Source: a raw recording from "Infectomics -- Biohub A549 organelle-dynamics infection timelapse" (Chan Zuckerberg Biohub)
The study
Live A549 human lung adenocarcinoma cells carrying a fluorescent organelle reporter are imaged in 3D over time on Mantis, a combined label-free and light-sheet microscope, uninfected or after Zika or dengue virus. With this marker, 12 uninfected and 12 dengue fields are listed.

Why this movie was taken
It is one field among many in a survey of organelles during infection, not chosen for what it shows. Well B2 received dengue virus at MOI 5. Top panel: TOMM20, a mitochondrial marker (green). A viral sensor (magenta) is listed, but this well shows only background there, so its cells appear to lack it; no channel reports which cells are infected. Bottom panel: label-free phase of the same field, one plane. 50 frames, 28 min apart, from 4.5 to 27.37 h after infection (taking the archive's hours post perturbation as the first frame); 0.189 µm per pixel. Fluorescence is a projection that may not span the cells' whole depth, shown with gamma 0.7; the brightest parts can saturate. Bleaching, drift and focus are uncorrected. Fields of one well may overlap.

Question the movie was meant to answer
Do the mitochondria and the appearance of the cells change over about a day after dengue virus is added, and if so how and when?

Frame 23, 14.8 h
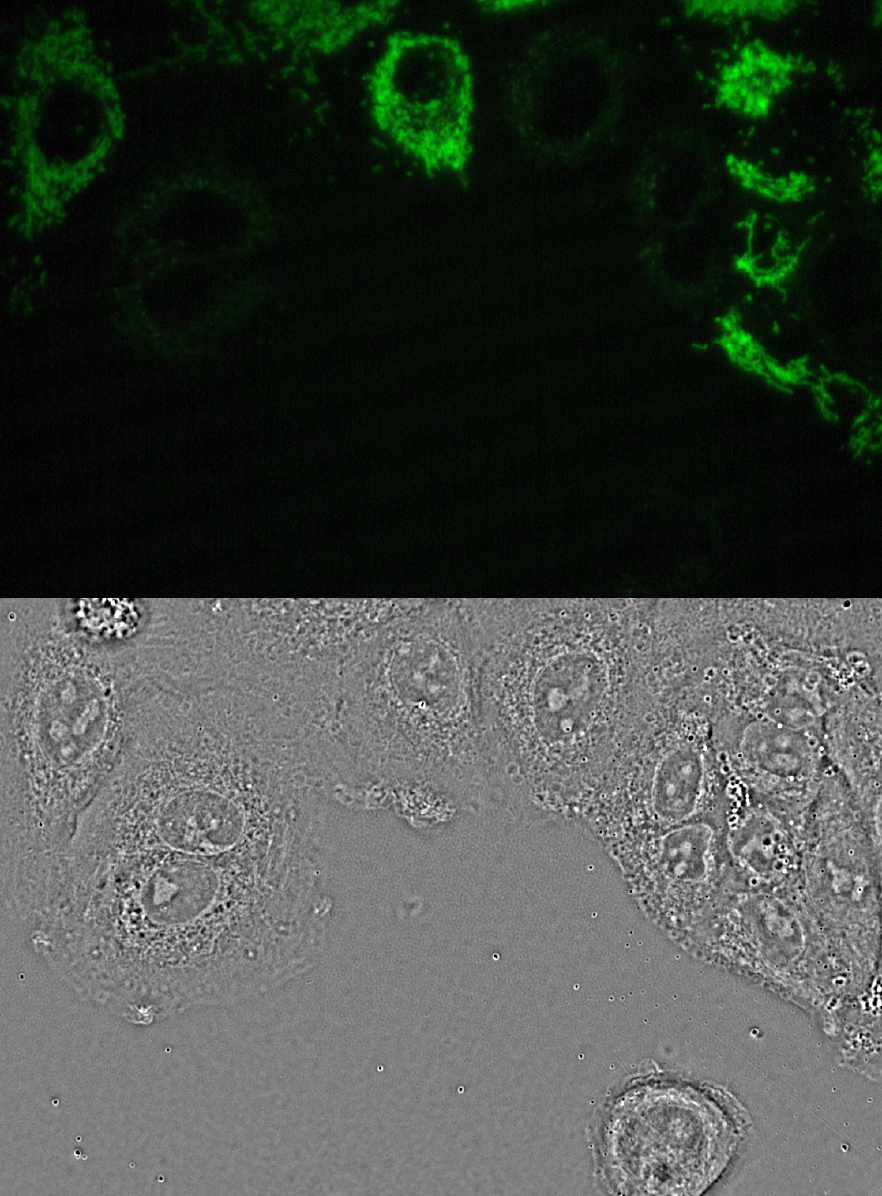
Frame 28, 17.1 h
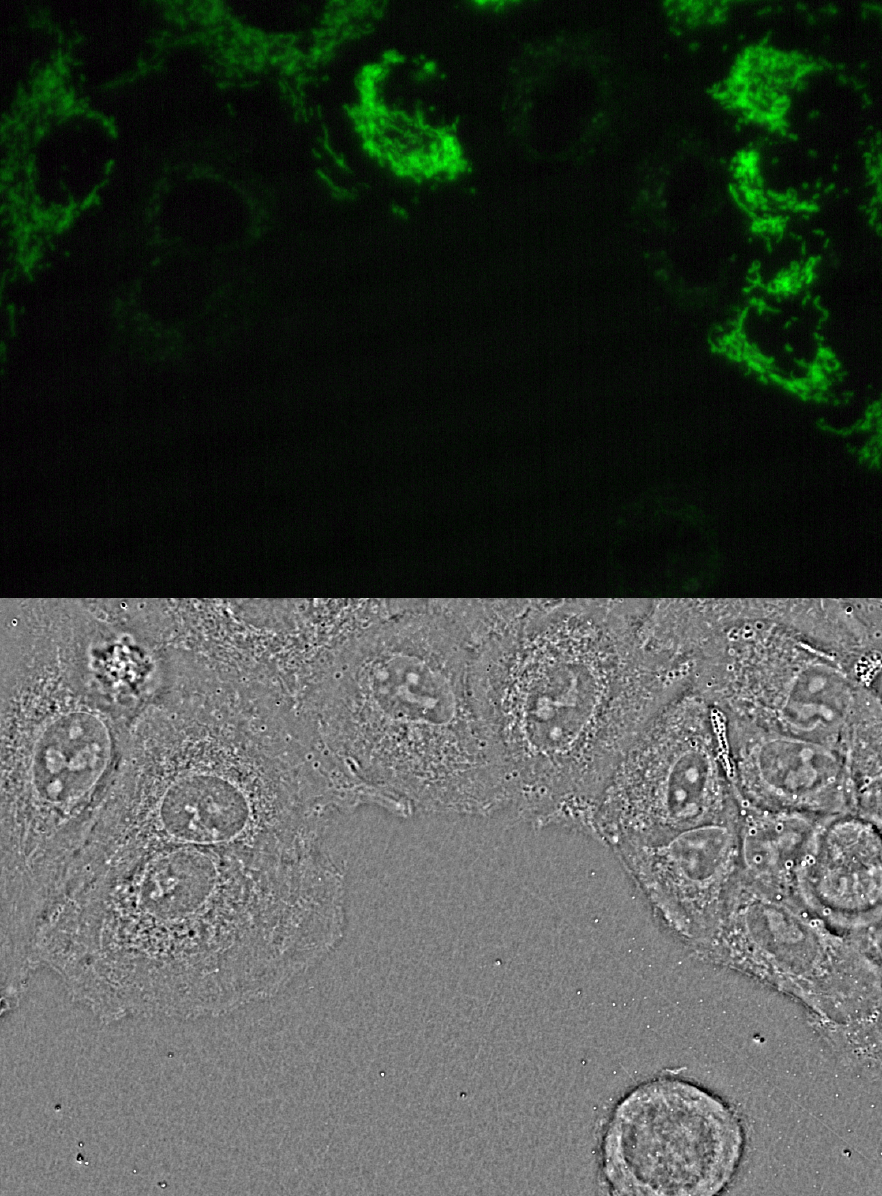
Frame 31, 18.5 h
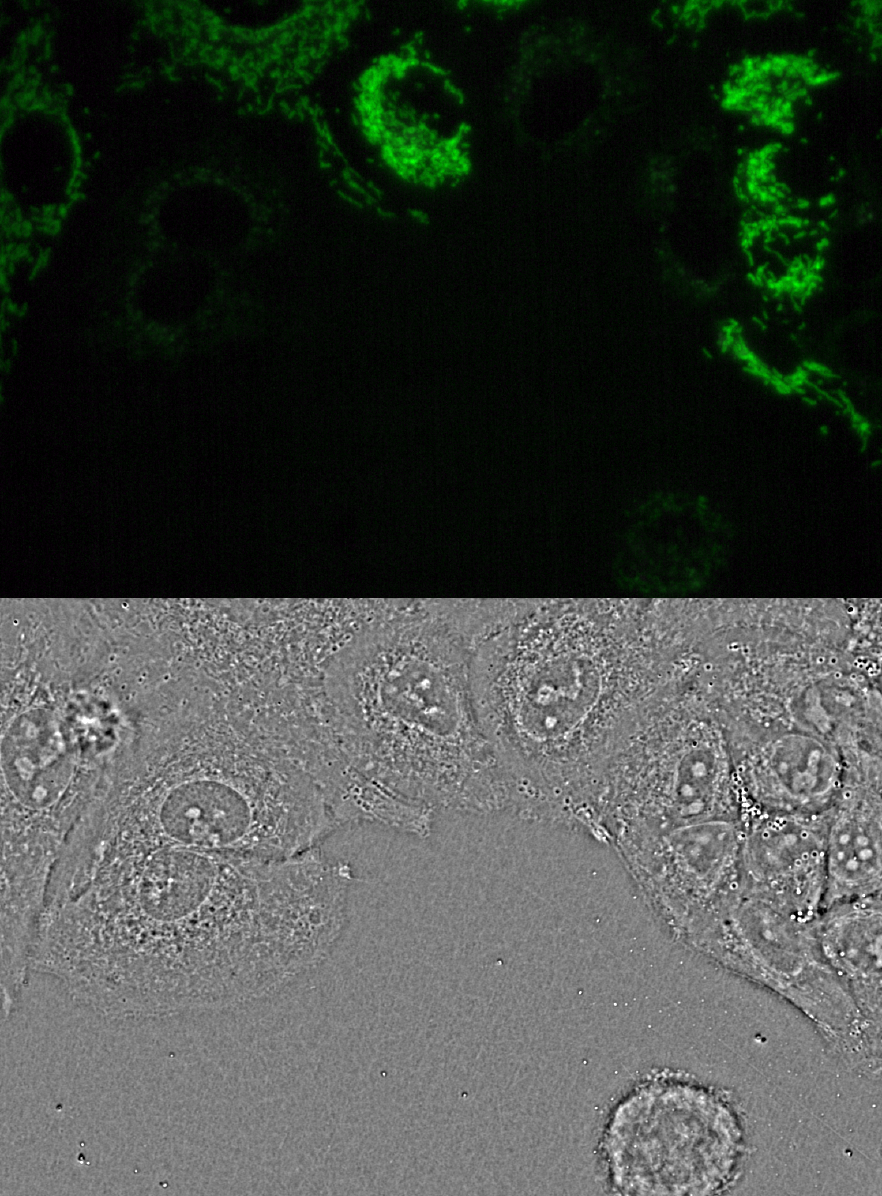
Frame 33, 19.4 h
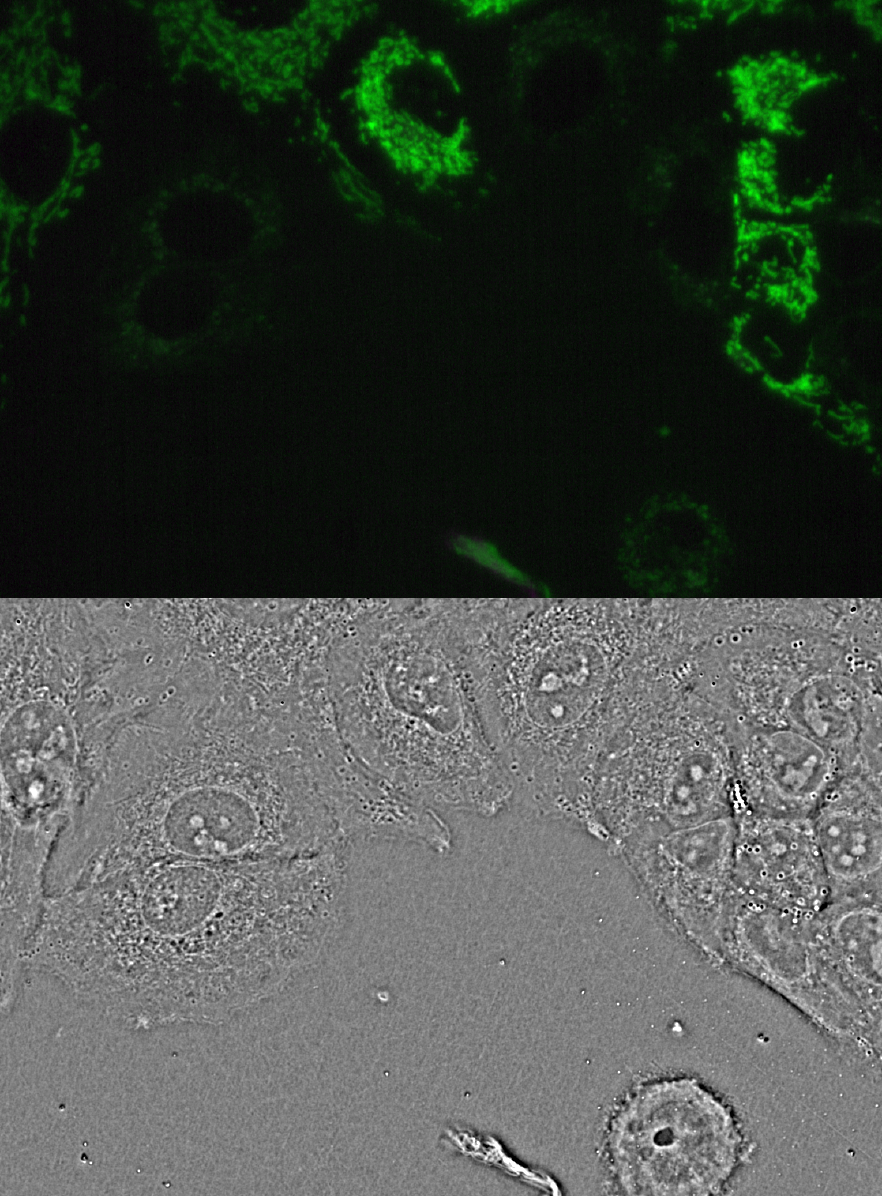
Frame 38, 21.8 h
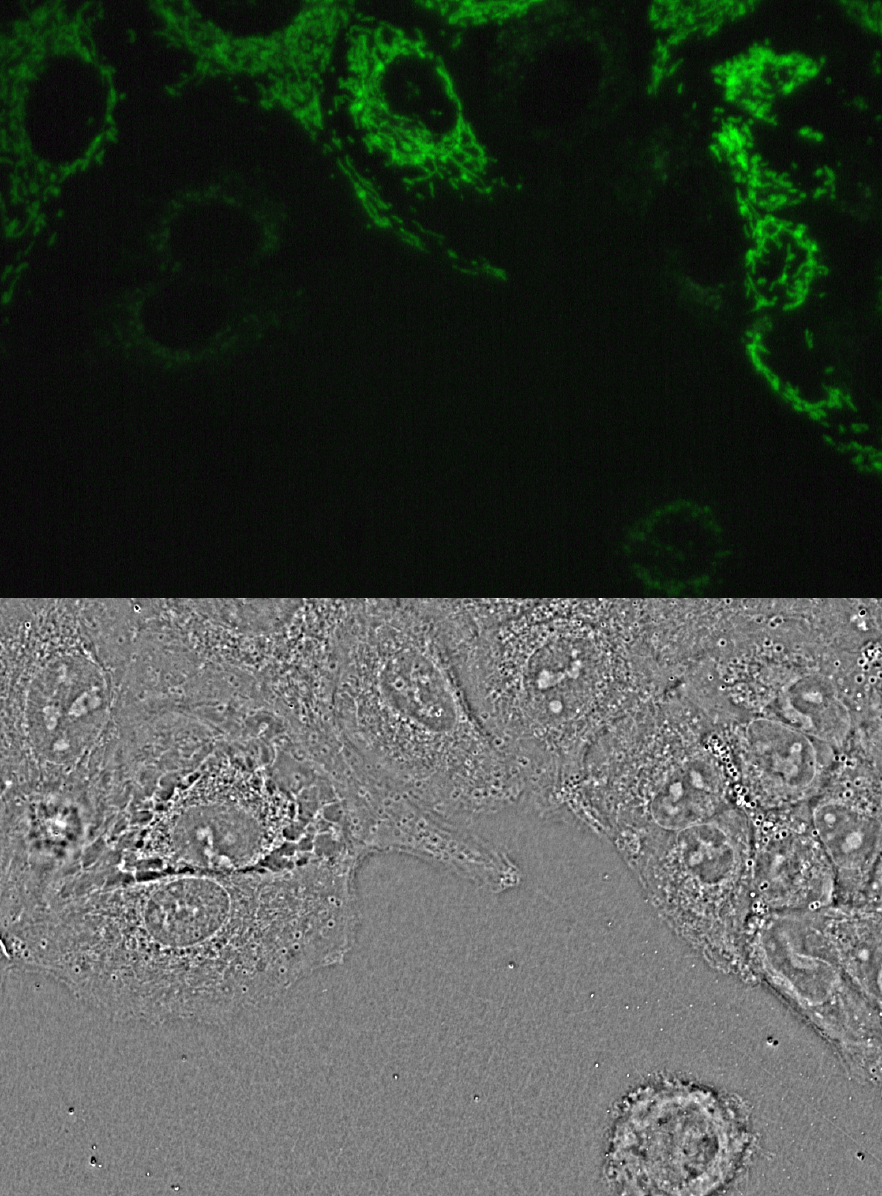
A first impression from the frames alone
A probable dead fragment moves to the edge of the cell that vacuolates, then shifts toward that cell's nucleus. Seen: the body appears at the upper edge at 14.8 h and crosses the left bright cell. It jumps downward between 18.5 and 19.4 h and lies at the middle cell's side when the spaces open at 20.4 to 20.8 h. From about 22 h it moves inward and upward over that cell, ending close to the coarsest vacuoles while the nucleus moves little. Known: epithelial cells can engulf apoptotic neighbours, and cargo then travels toward the nucleus along microtubules. Inference: the middle cell may be capturing the corpse, with vacuoles as macropinosomes or phagosomes. This is a non-viral, or indirectly viral, explanation for the main late phenotype. The corpse might also deliver virus.

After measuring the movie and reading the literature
Dead-cell debris moves onto a vacuolating cell
In one dish given dengue virus, a lump of probable dead-cell debris crossed one cell and then moved about 15 µm closer to the nucleus of a neighbour filling with vacuoles, but those vacuoles appeared on all measured sides at about the same time, so the movie gives no good evidence that the debris caused them or was swallowed.

Untested first: nothing in these files can show whether the lump is inside or on top of the cell, whether the cell is infected, or what corpses do to uninfected cells. Phase is a single plane, so overlap may be only superposition.

What is seen, in one event, matches the first reader's description. A granular lump about 12 µm across, probably the remains of a dead cell, enters at the top at 14.8 h, crosses the left cell, drops past its nucleus at 18.5-19.4 h, and lies at the middle cell's side when that cell vacuolates at 20.4-20.8 h. It then goes from 32-33 µm to 15-18 µm from the middle nucleus, while that nucleus stays 15-16 µm from its lower neighbour, so the approach is not drift.

The proposed cause is not supported. Texture rises in all five measured sectors within the same 28-min steps, and the far right side goes 65, 130, 223, 422 over frames 34-37 against 45, 110, 289, 364 on the left. The left cell, crossed first, did not vacuolate. In the three other dengue movies, 3 of 4 corpse contacts that I followed gave no cell-wide vacuolation in 5-8 h.

Some results go the other way. The steepest early rise is upper-left, the body's side becomes coarser after frame 41, vacuoles reach the lump's edge by frames 36-37, and 1 of 4 contacts elsewhere was followed by local vacuoles. The two sampled uninfected fields, from one well, had no corpses, so they test nothing about contact without virus.

The approach could be passive. The outer limit of vacuolated texture moves from about 33 to 23 µm and the lump stays about 6 µm inside it without trend, travelling about 60 degrees round the nucleus. That limit is threshold-dependent, and as a ratio the lump does move inward (0.89 to 0.65). Its sharpness varies opposite to the left nucleus (rho -0.52, p 0.046), but not significantly against the lower nucleus (-0.45, p 0.09), so a position above the cell is only suggested. I favour a lump carried on a contracting cell, at about 55%; late uptake remains possible at about 22%.

The nearest paper opened, PMC8121593, reports dengue-linked vacuolation of monocytes at 24 h and cites it for Zika in epithelial cells. What is left here is one cell's time course beside a corpse. No paper accompanies the data. Observation confirmed; causal reading not supported.

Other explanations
1. Late engulfment, after vacuolation began (about 22%). For: real inward motion, ending within the vacuolated zone about 15 µm from the nucleus. Against: gap to margin unchanged, sideways path, no visible cup or enclosing rim, texture still coarse at frames 48-50. Untested: membrane label, z-series.
2. The body triggers the vacuoles (first reader; about 10%). For: close in time, edge contact by frames 36-37, later left-side excess, and the local vacuoles in field_B_2_000000. Against: far side rises in the same steps as the near side; 3 of 4 other contacts without cell-wide vacuolation. 28-min sampling could hide a fast spread, and a diffusible signal is not excluded.
3. Cause of the cell's vacuoles: dengue cytopathic effect is plausible and compatible with the best explanation or with rival 1. For: corpses and vacuolated cells appear in dengue but not in the sampled uninfected frames. Against: no reporter, and most cells in the field keep flat cytoplasm; infection of this cell is unknown.
4. Other stress (light, ageing) or gaps between retracting cells read as vacuoles (about 13%). The dark slit on the lower border at frames 35-38 looks partly like a gap.
5. Drift artefact: rejected for the approach.

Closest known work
Nearest paper opened: PMC8121593 (matching passages). Dengue virus vacuolates human monocytes in whole blood at 24 h (82.5% v 24.1% in mock), linked to TNF-alpha; it also states that Zika virus causes massive vacuolation in human epithelial cells. Same: dengue exposure and vacuolation within about a day. Differs: blood phagocytes, stained samples, no live tracking, no corpse. Left as new: only a single-cell time course with a corpse nearby, n = 1, infection unknown.
Not opened, openings seen in search results: PMC9555206 (Zika-induced vacuoles as a sign of paraptosis in neural progenitors); PMC1082913 (monocytes take up dengue virus with huge vacuoles and phagosomes); PMC7448217 (airway epithelial cells can engulf apoptotic cells); PMC5712531 (review of non-professional phagocytes); PMC4329815 (macropinosome-derived extreme vacuolation).
No paper found reports a corpse setting off vacuolation in a dengue-exposed epithelial cell; the search covered titles and abstracts of one open collection only.

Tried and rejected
Automatic texture tracking of the body: failed near frame 33; replaced by by-eye positions. Phase-correlation drift on empty background: unreliable (one 226 px shift as debris passed); replaced by inter-nuclear distances. Background specks as a focus gauge: no relation. Body v lower-nucleus sharpness: not significant. Margin in fixed sectors: early values hit the search limit in a check, so only the later inward trend is usable. Bright mitochondrial signal at the body: none seen, which does not identify its origin. My earlier draft gave the body as about 8 µm; the crops give about 12 µm.
Could processing make this? The phase panel is one plane, so the body and cell can overlap without touching, and focus shifts change apparent texture: overlap in this view is not evidence of uptake. A focus change alone is an unlikely source of the vacuoles, since the lower cell beside it does not change likewise (25 images). The fluorescence projection is not used for the track.

